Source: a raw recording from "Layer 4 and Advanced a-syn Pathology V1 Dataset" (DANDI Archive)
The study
Alpha-synuclein preformed fibrils, which seed Lewy-like aggregates, were injected into mouse primary visual cortex (V1), and neuronal calcium was imaged there in vivo: layer 4 at 3-6 months after injection, and other mice at an advanced stage.

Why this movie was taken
It is one of many recordings collected to follow V1 activity after injection, and was not chosen for what it shows. It is a spontaneous activity run in live Scnn1a-Cre:GCaMP8s mouse 1155, 3 months after injection; the file does not say whether this mouse got fibrils or was a control. GCaMP8s, mainly in layer 4 excitatory neurons, brightens when they fire; it does not label aggregates. Two-photon imaging, one plane. Left: fluorescence, fixed contrast. Right: same field, dF/F above each pixel's 30th percentile in this clip, 0% (black) to +113% (white); fine speckle is noise, embossed edges are motion. The clip is 59.6 s (150 frames, 0.4 s apart, each averaging 4 raw frames at 10 Hz), an excerpt of a 3000-frame run. Frames were rigidly aligned (shifts up to 6 px) and smoothed; bleaching is uncorrected. Scale not recorded; orientation may be rotated or mirrored. No stimulus times are given.

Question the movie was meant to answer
What spontaneous calcium activity, if any, do labelled V1 neurons show at this stage, and how is it distributed across cells and time?

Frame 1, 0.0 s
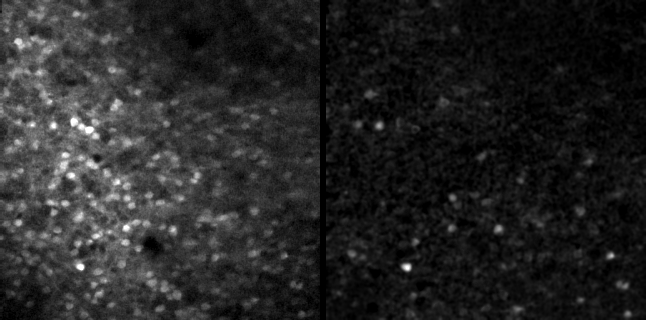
Layer 4 of this mouse's visual cortex is in a sparse firing state: a dozen or two scattered cell bodies stand clearly above their own baseline, one of them strongly, while most labelled neighbours are near theirs. The densely packed round somata are mainly Scnn1a-Cre excitatory neurons, and the haze between them is probably their dendrites and axons plus out-of-focus cells. Unlabelled dark holes are probably blood vessels, and the dim upper region may be shaded by a surface vessel or express less sensor.

From other work, these neurons receive visual thalamic input, excite one another locally, are restrained by inhibitory interneurons, and pass activity to layer 2/3. When one spikes, calcium enters through voltage-gated channels and binds GCaMP8s, which brightens quickly and fades over hundreds of milliseconds or longer, so each 0.4 s frame shows recent spiking, probably bursts, rather than single spikes.

Raw brightness is not activity. The brightest clustered somata barely register in dF/F, so they may simply hold more sensor or resting calcium, or fire steadily. The active cells are intermingled with quiet ones, with no field-wide event. The run asks how spontaneous firing is shared among cells and over time; fibril effects cannot be judged here, because treatment is unknown and aggregates are unlabelled.

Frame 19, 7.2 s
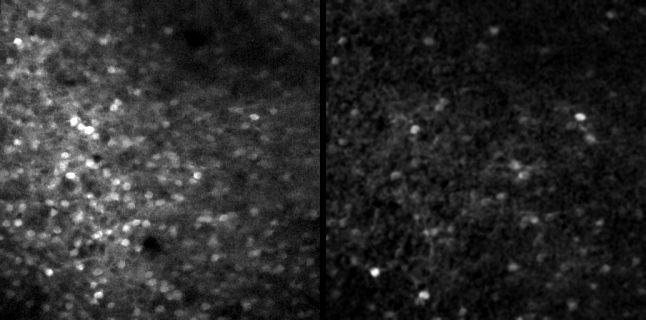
Layer 4 firing stays sparse, but the set of active neurons turns over within seconds. The strongest cell at the start has sunk most of the way to baseline by 2.4 s, as expected when spiking stops and calcium is pumped out. Other cells take over at different times: a touching pair brightens at 2.4 s and then fades, while a lone soma in the dimmer right-hand tissue is bright by 4.8 s, dims, and is strong again at 7.2 s, suggesting renewed firing. Two lower cells peak in turn, one fading as the other climbs. Signals lasting several seconds outlive a single GCaMP8s transient, so they probably reflect repeated spikes.

One correction: a soma in the brightest cluster has been clearly active since 1.2 s, so its earlier quiet was a pause, not steady firing.

The haze and several weaker somata are slightly raised at 7.2 s, perhaps from shared input, though a small focus shift could do the same. The ridged texture at 2.4 s is movement.

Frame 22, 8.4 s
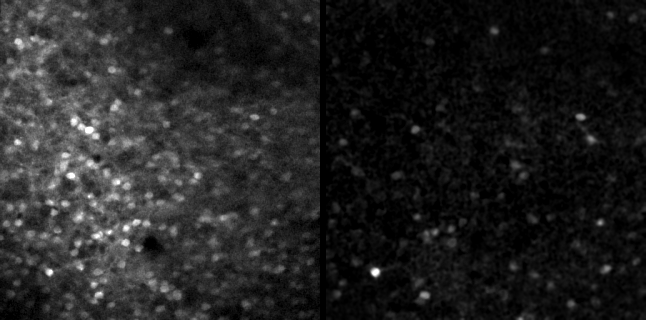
Layer 4 is settling back from the slightly raised state at 7.2 s: the haze falls step by step to near baseline by 8.4 s, and many weaker somata dim with it. A brief shared input ending would fit, with calcium clearing from many fine processes. But the whole field dims by about 6-7%, and quiet somata lose contrast in nearly the same proportion, so a change in overall image brightness is at least as likely as neuropil activity. The somata keep their places and outlines, which weakens the focus-shift explanation without excluding it.

Individual neurons do not all follow this decline. The strong lower cell stays near its peak throughout, probably through continued spiking, and thin processes are lit around it at 7.6-8.0 s, probably dendrites filling with calcium during back-propagating spikes. The other lower cell dims modestly, as does a neighbouring pair in mid-field that held until 8.0 s. In the dimmer tissue, the lone soma weakens as the cell beside it strengthens modestly, and two somata further down also rise. A small cluster near the lower vessel stays weakly active as the haze drops. Firing therefore still seems largely cell-specific, perhaps on top of a weak common component.

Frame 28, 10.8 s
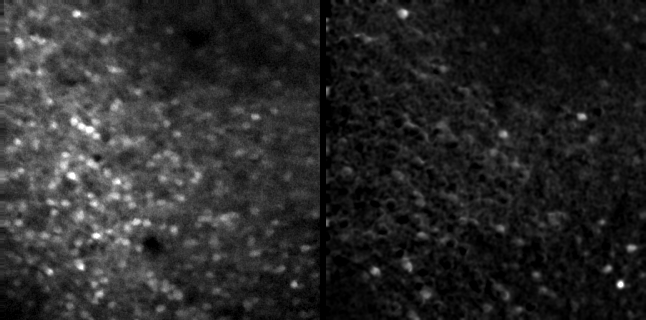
Layer 4 firing stays sparse and keeps changing hands, and the strong lower neuron's calcium signal reaches well beyond its soma. The thin process lit since about 7.6 s can be followed farthest at 8.8 s; it is probably a dendrite in the imaging plane carrying back-propagating spikes. A soma lying along its path brightens at 9.2 s, but adjacency alone does not show a connection. The strong cell then fades over the next two seconds, probably as spiking slows, while the other lower cell, which had dimmed, recovers by 9.2 s before weakening again, so it likely fired anew.

Other neurons join in at separate places: one far to the lower right switches on at 10.0 s, one near the top by 10.4 s, and one in mid-field strengthens.

The tissue is also moving, with ridges from 9.2 s and blurred somata by 10.8 s, so late dimming and raised haze cannot be read as activity. The mouse may have moved, possibly with a change in arousal.

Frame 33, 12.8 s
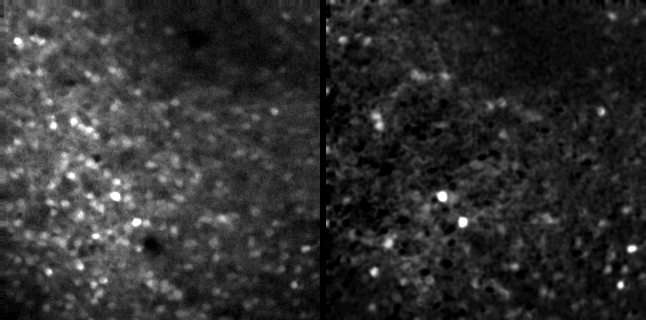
Layer 4 recruits a new small set of neurons while the brain keeps moving. Two mid-field somata near the lower vessel appear active at 11.2 s, both weaken in the smeared frames at 11.6 and 12.0 s, and return at 12.4 s. That dip could be blur rather than a pause in firing. By 12.8 s the upper of the two brightens sharply while its immediate neighbour does not, so this rise is probably a burst in that cell rather than a tissue shift.

Other neurons keep their own timing. The lower-left cell peaks at 11.2 s and then fades, an upper-left soma switches on at 11.2 s and weakens by the end, and a neighbouring pair in the left cluster strengthens by 12.8 s. In the dimmer tissue, the lone soma falls as a different neighbour, not the one that rose around 8 s, takes over.

Movement and firing coincide, but nothing here shows that arousal drives these cells. The haze is higher at 12.8 s among dark, soma-sized gaps, which could reflect neuropil activity around quiet cells. The pattern of quiet somata also matches the usual view less well from 11.2 s, so a small depth change is at least as likely.

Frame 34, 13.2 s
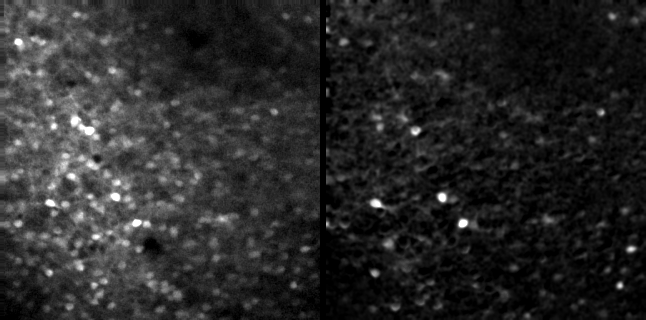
Layer 4 adds a new strong burst while two neurons already active stay high. To the left of the mid-field pair, a soma that barely stood out at 12.8 s becomes one of the brightest by 13.2 s, and a tapering process lights up on its right side. This fast joint rise is probably calcium entering the soma and a proximal dendrite during several spikes, because tissue shift alone would not be expected to produce so large a change. A soma in the brightest cluster also rises, with a dimmer centre that fits sensor kept out of the nucleus, though displacement contributes to some of the rims seen here.

The mid-field pair holds, probably through continued spiking and slow calcium clearance. The left-cluster pair fades markedly, and the two lower-right cells dim modestly.

The haze drops within 0.4 s as its texture turns to rims and crescents. This makes a movement or focus contribution to the 12.8 s haze more likely, without excluding neuropil activity.

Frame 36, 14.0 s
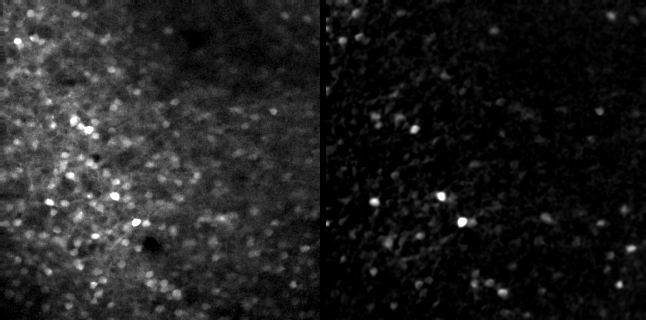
Layer 4 keeps the same few strong neurons going, and the newest burst outlasts its dendritic signal. The left soma that flared at 13.2 s stays close to its peak through 14.0 s, while the process beside it loses more than half its signal by 13.6 s and is barely visible at 14.0 s. This probably reflects faster calcium clearance from the thin process, which has a high surface-to-volume ratio, while the soma keeps spiking or clears its calcium slowly. A slight shift of the process out of the plane could also contribute. The upper and lower mid-field cells stay near their peak, so they are probably still firing.

The active soma in the brightest cluster looks filled by 13.6 s, so its dim centre at 13.2 s was more likely displacement than a sensor-free nucleus; it then eases only slightly.

At 14.0 s a diagonal row of somata low in the field and a few at the upper left stand out together, while the haze drops further. Local co-firing is possible, but the vessel outlines also change, so a slightly different focal plane may have brought these cells into view. Whether they persist should help separate the two.

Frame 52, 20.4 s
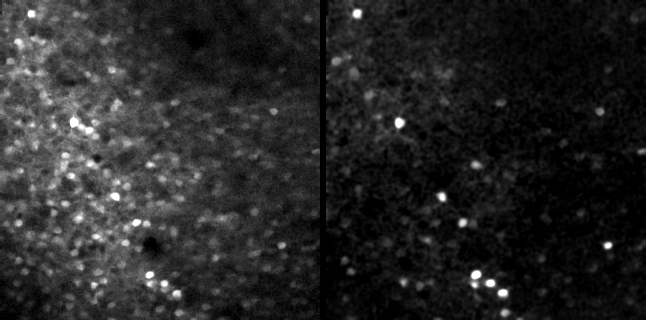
Layer 4 keeps its mosaic of independent firing, and the low diagonal row proves to be a persistently active group. Its lower-right member leads at 15.2 s, the upper one joins strongly by 16.0 s together with a dimmer soma touching it from below, and the middle one catches up only around 19.2-20.4 s. This staggered growth favours firing over the focal-plane explanation raised at 14.0 s. Holding calcium this high for seconds probably requires repeated spiking, but shared input or mutual excitation is only a guess.

Elsewhere the active set turns over. The left soma and the earlier lower-right pair fade, while another lower-right neuron takes over from 16.0 s. The lower mid-field cell declines gradually; its upper partner dips and recovers.

By 20.4 s a different soma in the brightest cluster and one at the upper left have risen within about a second, probably through bursts. Haze also rises around them, with faint thread-like processes near the cluster cell. Because it rises in the upper left but hardly at all in the lower right, and somata stay sharp, neuropil activity is more plausible than at 12.8 s, though a small focus change remains possible.

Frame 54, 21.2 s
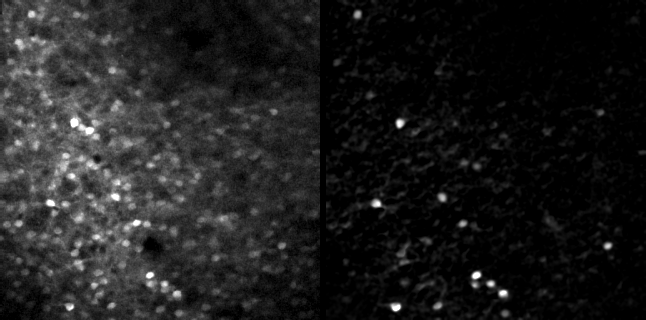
Layer 4 recruits one new neuron and brings back another while most of the active set weakens. A soma near the lower left edge, at baseline at 20.4 s, is bright by 20.8 s and stronger at 21.2 s. A second, further up on the left, is the soma that burst at 13.2 s; near baseline since about 17.6 s, it is only faint at 20.8 s but strong 0.4 s later, so it has probably fired a second burst. Such compact, near-saturating rises are probably bursts, since their immediate neighbours do not brighten alike, and the stagger suggests each cell has its own timing.

The brightest-cluster cell stays high, as do the upper and lower-right members of the diagonal row, probably through continued spiking plus slow calcium clearance. The row's middle member, the mid-field pair and the upper-left soma dim.

Haze and weak upper-left somata sink by 20.8 s, and the threads near the cluster cell vanish. Ridged texture appears at the same time, so movement or refocusing may explain much of this drop, which weakens my neuropil reading at 20.4 s and makes the modest somatic dimming uncertain.

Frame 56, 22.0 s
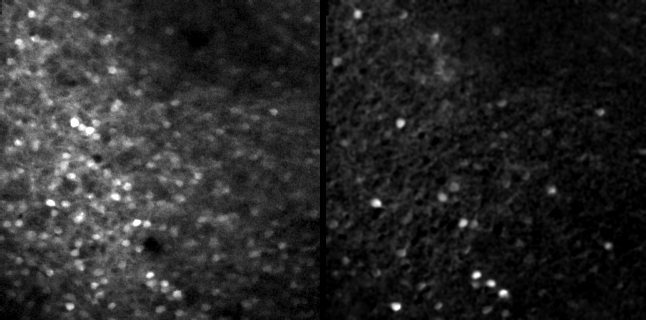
Layer 4 keeps its strongest neurons active while the signal between cells rises again. The haze climbs within 0.4 s and persists at 22.0 s, with dark soma-sized gaps in it. This could be calcium in neuropil around quiet cell bodies, probably from shared input. But it follows the ridged frame at 21.2 s, and the upper vessel looks sharper now, so tissue returning to an earlier plane is an equally good explanation.

Cell-specific changes are clearer. A soma in the dimmer right-hand tissue switches on by 21.6 s and stays on, and one just above the upper mid-field cell strengthens gradually; both probably began firing. The lower mid-field cell dips, then recovers, while the lower-right neuron fades. The two recent lower-left recruits and the diagonal row largely hold, consistent with continued spiking.

Near the border of the dim upper region, a diffuse patch with a small bright spot above it appears and lasts. It may be dendrites or an out-of-focus active cell, but a focus change is possible.

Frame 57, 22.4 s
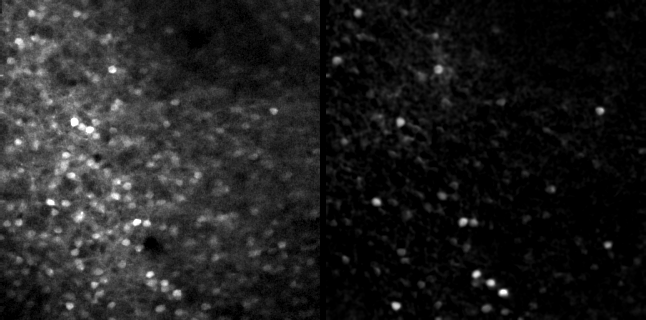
Layer 4 loses its diffuse signal again while its strong neurons mostly stay active, so the two kinds of signal are largely separable. The haze falls within 0.4 s over most of the field, lingering near the brightest cluster and the upper left. A brief shared neuropil input could have ended, but the changed texture keeps tissue movement equally plausible.

Within the diffuse patch at the border of the dim upper region, one compact soma now stands out strongly, also in raw fluorescence. That cell probably fired a burst; the surrounding patch may have been its processes or neighbours, though refocusing could have sharpened it. The lower mid-field cell's right-hand neighbour also strengthens as the haze falls, favouring new spiking.

The diagonal row persists, while the cluster cell and the left recruit dim modestly. The soma above the upper mid-field cell sinks with the haze, so its earlier rise may have been partly background rather than its own firing.

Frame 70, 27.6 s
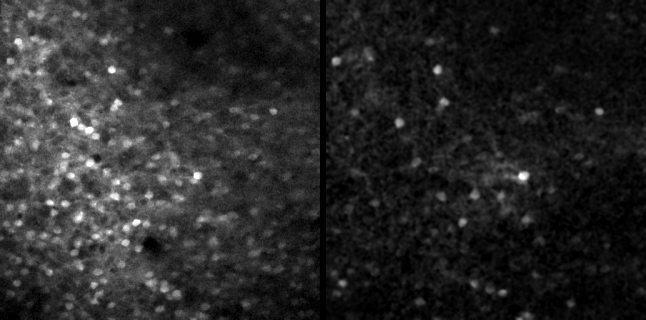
Layer 4 retires much of its active set, then one mid-field neuron fires what is probably a strong burst. That soma, on the edge of the dimmer tissue, is near baseline at 26.8 s and the brightest cell at 27.6 s. Faint streaks fan from it toward the brighter tissue, probably dendrites filling with calcium during back-propagating spikes, though crossing neuropil may contribute.

The diagonal row winds down unevenly: its upper and middle members fade by 24.0 s, while the lower-right one, which led the rise, lasts longest and dims over the next seconds. The lower-left recruit drops close to baseline by 24.0 s and the one above it sinks more slowly. In the dimmer tissue, the soma that took over from the lone cell around 12 s is active again and peaks near 24.0 s, then weakens.

The cluster cell and border soma persist throughout, though the cluster cell dips around 27.2 s, probably through repeated spiking. Below the border soma, a close group rises by 24.8 s, dips and partly recovers. Haze also rises and falls, so weak changes in step with it remain ambiguous.

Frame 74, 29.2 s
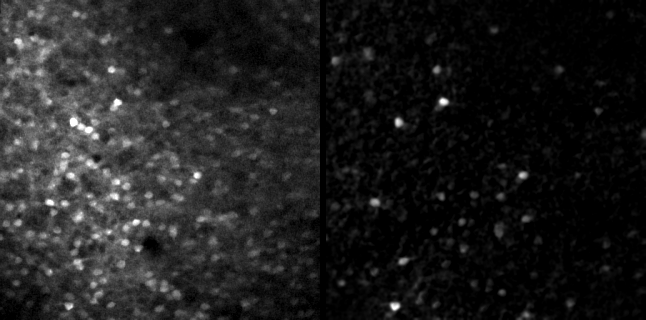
Layer 4 passes its strongest activity from the mid-field cell to a member of the close group below the border soma. That neuron climbs in steps from 27.6 s to a peak at 28.8 s and stays high, while the neighbour touching it remains dim, so the drive is probably repeated spiking in one cell rather than in the whole group. A faint thread runs from it toward the upper left from 28.0 to 28.8 s, possibly a dendrite, though movement ridges confuse it at 28.8 s. The cluster cell also strengthens by 28.4 s.

The mid-field cell's streaks largely vanish by 28.4 s while its soma stays bright, then dims. This order fits faster calcium clearance from thin dendrites once spiking slows. The border soma and the recently active cell in the dimmer tissue weaken too.

At 29.2 s the haze collapses just after the ridged frame, so movement may contribute. Yet three somata on the left and lower left brighten against that drop, one strongly, favouring renewed firing. None is new: two were recruited around 21 s, one of which had also burst at 13.2 s, and the third brightened at 9.2 s, so these cells fire in separate bursts seconds apart.

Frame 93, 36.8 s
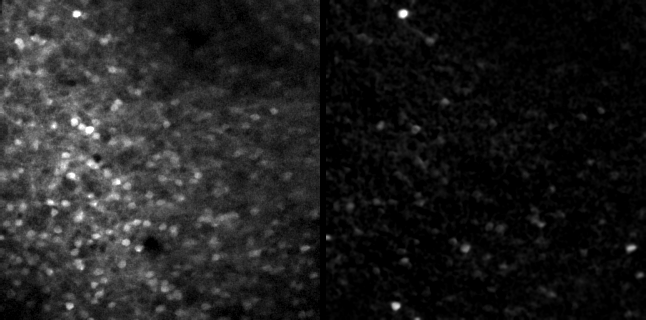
Layer 4 enters a quieter spell, then a few neurons fire strongly again. The leading neuron of the close group and the cluster cell dim over seconds, while the border soma and the mid-field cell sink to near baseline, as expected when spiking slows and calcium is cleared. A soma in the dimmer tissue is active by 30.0 s and strongest around 31 s, then fades. At 32.4 s the whole field darkens by about 15% and recovers within a second; bright, dim and empty regions change together, so that blackout is not evidence of silence. The lull around it is real, however: few somata stand out even when this is allowed for, perhaps because shared input is weaker.

Renewed firing is cell-specific. A soma near the top, also active around 10.8 s, rises sharply at 34.0 s, sags, and rises again at 36.4 s to be the strongest, so it probably fired two bursts; a faint thread leading from it toward a weakly active soma may be a dendrite. The lowest left soma, faded by 31.6 s, is bright again at 35.2 s together with a neighbour above it. The same two rose together at 29.2 s, so they may share an input. A lower-right neuron also rises by 36.8 s.

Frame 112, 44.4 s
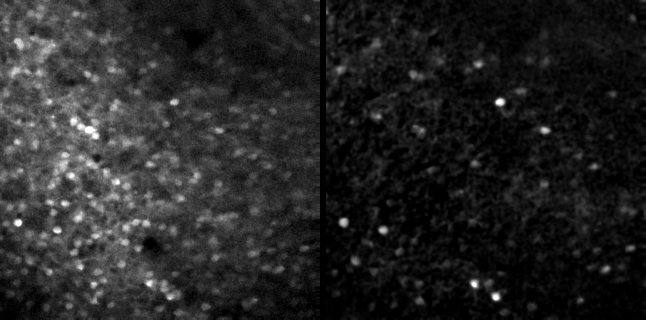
Layer 4 hands activity to a fresh set of neurons, including new members of the patch that holds the low diagonal row. A soma just below the row's lower-right member is weakly active at 42.0 s and strong by 43.2 s. The cell touching the upper member, which fired beside the row at 16-21 s, joins by 44.4 s, while the three somata that dominated the earlier episode stay near baseline or only weakly raised. Different neighbours therefore carry this episode. Shared local input could favour the patch, but two episodes cannot establish it.

Before this, the weak soma near the top neuron brightens by 38.0 s, just after the lone cell in the dimmer tissue flares again at 37.2 s; all three then dim. The general collapse at 39.2 s coincides with smeared somata, so it is not evidence of silence.

At 40.8 s a mesh-like patch lights up on the left and fades over the next few seconds. Being local, it may be dendrites or neuropil, though defocus remains possible. A lower-right soma stays strong from about 40 s. Two left somata peak in turn, by 43.2-43.6 and 44.4 s, and one at the border of the dim upper region is active from 42.0 s and strongest at 44.4 s, probably through repeated spikes.

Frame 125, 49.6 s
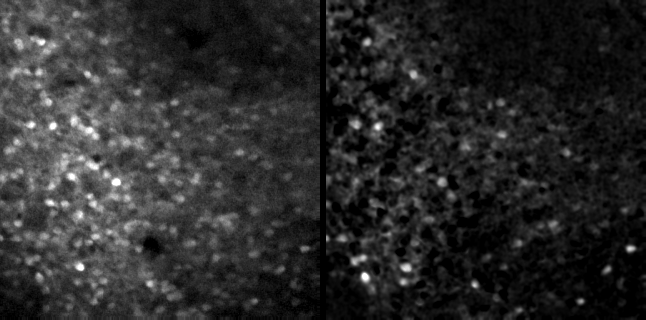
Layer 4 sinks into another lull, and the abrupt field-wide rise that ends it is probably movement rather than a synchronous burst. The border soma stays strong through 46.0 s, then dims markedly by 48.0 s, as do the left somata; a lower-left neighbour peaks briefly at 45.2 s. These staggered declines fit each cell slowing its spiking while calcium is cleared, although the haze falls too. In the patch around the diagonal row, the soma that led at 42-43 s fades first. The row's original lower-right member, right beside it, then brightens briefly at 46.0 s, and the cell touching the upper member outlasts both. Neighbouring cells thus trade activity within a few seconds. One neuron near the lower-right edge stays active throughout.

At 49.6 s, haze surrounds dark soma-sized gaps while the brightest cluster dims in raw fluorescence, other somata appear on the left and an upper-left vessel emerges. This favours a different tissue depth. Several lower-left somata are now very bright and may be firing, but could simply have entered the plane. The later frames should show whether they persist.

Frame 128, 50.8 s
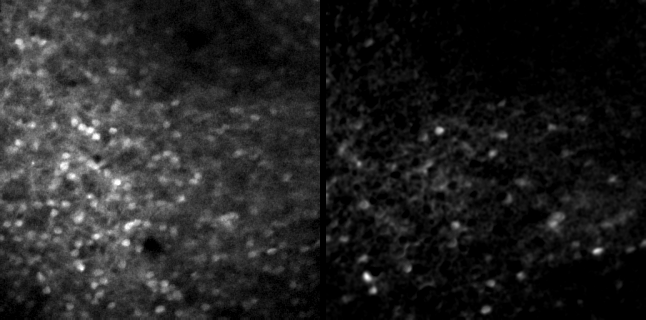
Layer 4 is returning to its earlier imaging depth after the displacement at 49.6 s, which supports movement rather than a synchronous burst. The haze falls in steps and the dark soma-sized gaps shrink, while the brightest cluster recovers in raw fluorescence. Two left somata and the upper-left cells that stood out at 49.6 s hold at 50.0 s, then fade and are nearly gone by 50.8 s, some from raw fluorescence as well. They probably left the plane, so their disappearance is not evidence that they stopped firing.

A few signals survive the shift. The strongest lower-left soma stays bright in every frame and the one just below it stands out from 50.4 s, so this pair is probably firing; another lower-left soma fades. A soma right of the brightest cluster and one toward the lower right emerge at 50.4 s and are compact and strong at 50.8 s. Both may be new bursts, but because they appear as the tissue resettles, re-entry of already active cells remains possible.

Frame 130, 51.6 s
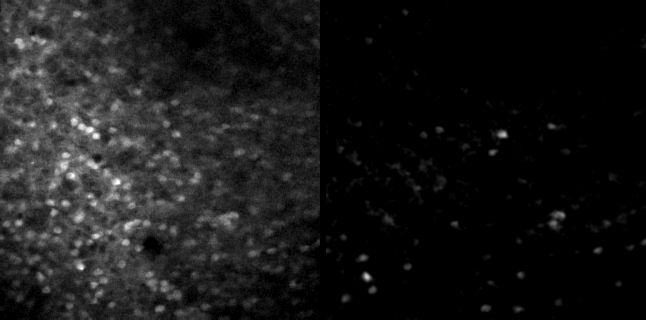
Layer 4 is back to a few compact active somata against a quiet background, as the diffuse signal left over from the displacement fades to near baseline in two steps. The tissue is mostly resettled by 51.2 s, and a crescent-shaped soma on the lower left becomes round again. The last step is different: the whole field darkens by about 8% and the contrast of quiet somata falls with it, which points to a drop in overall image brightness more than to a change in neuropil activity. Only faint patches remain on the left and in mid-field.

One mid-field soma near the dimmer tissue strengthens at each step as the haze drops and also emerges in raw fluorescence, which favours new spiking. The strongest lower-left soma stays high, probably through continued firing, while the one just below it weakens.

The two candidate bursts at 50.8 s, right of the brightest cluster and toward the lower right, both fade over 0.8 s. Brief firing followed by calcium clearance would fit, but so would passage through the plane. In the dimmer tissue, a blurred patch resolves into adjoining somata that remain moderately active.

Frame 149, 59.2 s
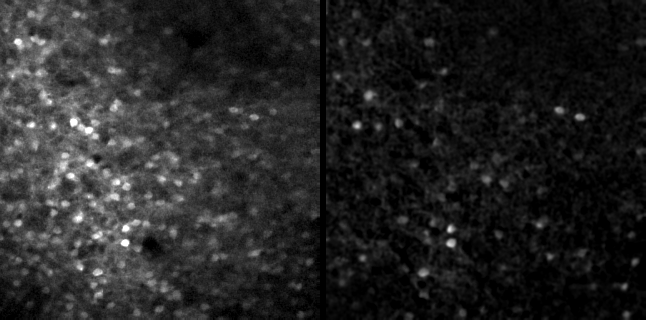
Layer 4 passes its activity from the mid-field neuron to small local groups whose members peak at different times. The mid-field soma stays strong through 54.0 s and is nearly at baseline by 58.0 s, as expected when spiking stops and calcium is cleared; the lower-left pair also dwindles.

In a row ending at the brightest cluster, the middle soma rises from about 53 s and peaks at 55.6 s, as an upper-left soma brightens with it; then the outer-left one overtakes it by 58.0 s. The tissue pattern seen during the 49.6 s displacement returns weakly at 54-56 s, so depth may help that peak, but the row stays active after it ends. Beside the lower vessel, one soma is bright by 58.0 s and its neighbour joins by 59.2 s; two cells in the dimmer tissue also rise in turn, starting with the lone one active early in the clip. Shared input could recruit neighbours, but the staggered timing suggests each fires its own bursts. A mid-field soma shows a thin process at 58.0 s, probably a dendrite, which vanishes as the soma dims.

The ridged haze at 55.2 s is mostly movement; that at 59.2 s remains ambiguous. Overall, this clip shows sparse, weakly coordinated firing with rapid turnover.

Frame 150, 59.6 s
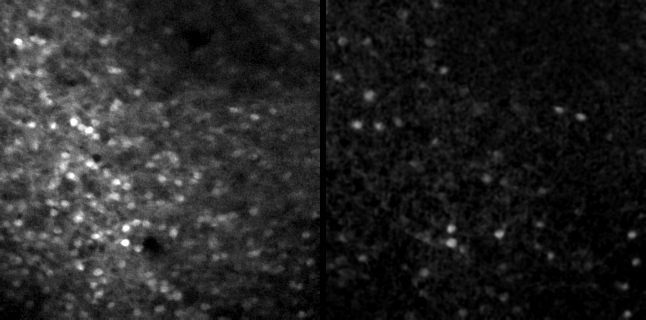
Layer 4 ends the clip still passing activity from cell to cell. Across the lower vessel from the active pair, a soma only slightly raised at 59.2 s is strong 0.4 s later and also emerges in raw fluorescence, so it probably fired a burst. A far lower-right neuron brightens too, and the middle member of the row strengthens again while its neighbour in the brightest cluster dims. These opposite changes are hard to explain by a common input.

The pair beside the vessel stays high, probably through recent spiking and slow calcium clearance. A thin process now reaches the lower cell from the upper left; it may be a dendrite filling with calcium, although a weaker segment was there before and passing neuropil is possible.

The soma below the pair fades, as do the two cells in the dimmer tissue. The upper vessel's outline changes as well, so a shift in depth may contribute to these declines and to the fading of weaker somata.

